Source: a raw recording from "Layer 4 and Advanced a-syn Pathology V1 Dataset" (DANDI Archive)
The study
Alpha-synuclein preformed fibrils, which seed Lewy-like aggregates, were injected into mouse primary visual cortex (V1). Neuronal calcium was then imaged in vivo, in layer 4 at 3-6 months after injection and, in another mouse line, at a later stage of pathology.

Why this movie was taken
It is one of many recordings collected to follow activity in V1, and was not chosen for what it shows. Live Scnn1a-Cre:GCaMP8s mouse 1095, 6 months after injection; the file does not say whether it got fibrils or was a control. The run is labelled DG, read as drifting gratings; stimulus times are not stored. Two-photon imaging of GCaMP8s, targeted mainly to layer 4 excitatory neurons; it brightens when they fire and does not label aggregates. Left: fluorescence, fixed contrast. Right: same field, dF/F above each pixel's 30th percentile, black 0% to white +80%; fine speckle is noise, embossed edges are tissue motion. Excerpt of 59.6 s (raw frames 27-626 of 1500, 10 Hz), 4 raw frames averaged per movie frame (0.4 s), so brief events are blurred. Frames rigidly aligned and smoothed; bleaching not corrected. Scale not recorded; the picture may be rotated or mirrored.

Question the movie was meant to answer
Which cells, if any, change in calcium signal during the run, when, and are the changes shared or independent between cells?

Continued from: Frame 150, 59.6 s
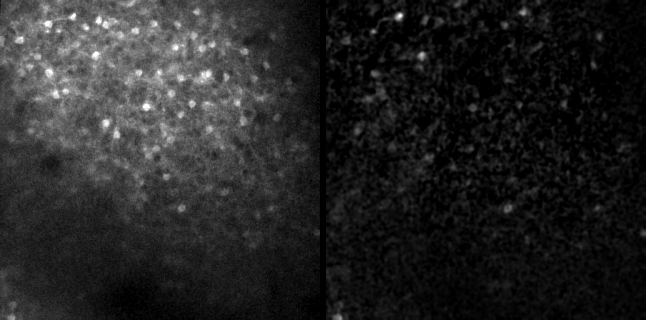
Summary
Layer 4 excitatory neurons in V1 normally carry thalamic visual input, amplified by recurrent excitation, to layer 2/3; GCaMP8s reports their recent firing as brightening. In this run, activity was sparse and passed continually between small sets of neurons. About a dozen somata were raised at 0 s. Some cells held signal for seconds (a far-flank cell from about 0.8 to 10.4 s; an upper-edge cell at 4–9 s and again at 40–49 s). Some gave short, probably burst-like signals (outer flank, 16.0–18.4 s; another from 53.2 s, both with nearby processes). Others returned after pauses: one outer-flank neuron peaked at 6.4, 10.0, 14.0, 18.0 and 22.0 s, and the lower-edge cell active at 0 s was re-engaged near 10.4 s and from 37 to 46 s. One neuron beside the dim zone flashed at 27.6 s and then stayed active in repeated bouts from 35.2 to about 49.6 s. The lower-edge soma raised at 59.6 s is a different cell.

A diffuse neuropil signal rose and collapsed repeatedly underneath, falling by up to 13% in one frame. At most collapses the tissue stayed sharp and aligned, so focus explains few of them (10.8 s is the clear moving frame). Quiet, bright somata also changed proportionally less than the tissue between them, so uniform blood, laser or detector changes cannot be the whole cause, though they may contribute.

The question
The movie answers this better than the frames alone suggest. Many scattered layer 4 neurons changed, each with its own timing: neighbours often differed, and somata stayed raised when the shared signal had collapsed (22.8, 34.0, 54.0 and 59.2 s). Yet the activity is not simply independent. The neuropil swings together across the field with a period of 4.0 s, and single cells, after local neuropil is subtracted, carry the same period at differing phases. Three other grating runs, two from other mice, show the 4.0 s period in neuropil and cells; two spontaneous runs, one from this mouse, show neither. The most likely reading is a shared, stimulus-paced input from the grating cycle on which cell-specific firing is superimposed. In layer 2/3 of mouse V1, neuropil responses to gratings are likewise more reliable and more widely correlated than those of single cells (PMC5519560). Without stimulus times, which grating drove which cell remains unknown, and without treatment or aggregate labels nothing can be attributed to alpha-synuclein. Tissue motion (10.8, 23.6, about 51–54 s) makes weaker events uncertain.

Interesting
1. The 4.0 s rhythm. Neuropil troughs fall near 14.8, 18.8, 22.8, 26.8, 30.8, 34.4, 38.0, 42.4, 46.4 and 54.4 s, and the outer-flank neuron repeated the spacing for five peaks. I am confident of the period and fairly confident that it is the stimulus cycle. Screen light adding evenly to the detector is unlikely, because the swing in counts grows with labelled fluorescence. Test it with the stimulus log and blank-screen runs.

2. The neuron active for about 14 s outlasted three such cycles, so a single preferred stimulus may not explain it. It could be broadly tuned, intrinsically excitable or hyperactive; cortical neurons fired more after fibril seeding in another study, in layer 2/3 of somatosensory cortex (PMC8643497). The long activation is clear; its cause is a guess. Test it with repeated trials, tuning curves and later phospho-synuclein staining of the same cell.

3. Several somata are bright in raw fluorescence throughout yet show little dF/F. They could have high expression, raised resting calcium or steady firing hidden by the baseline. Confidence is low to moderate. Test with nuclear-filling checks, a calcium-independent marker or lifetime imaging, and targeted recording.

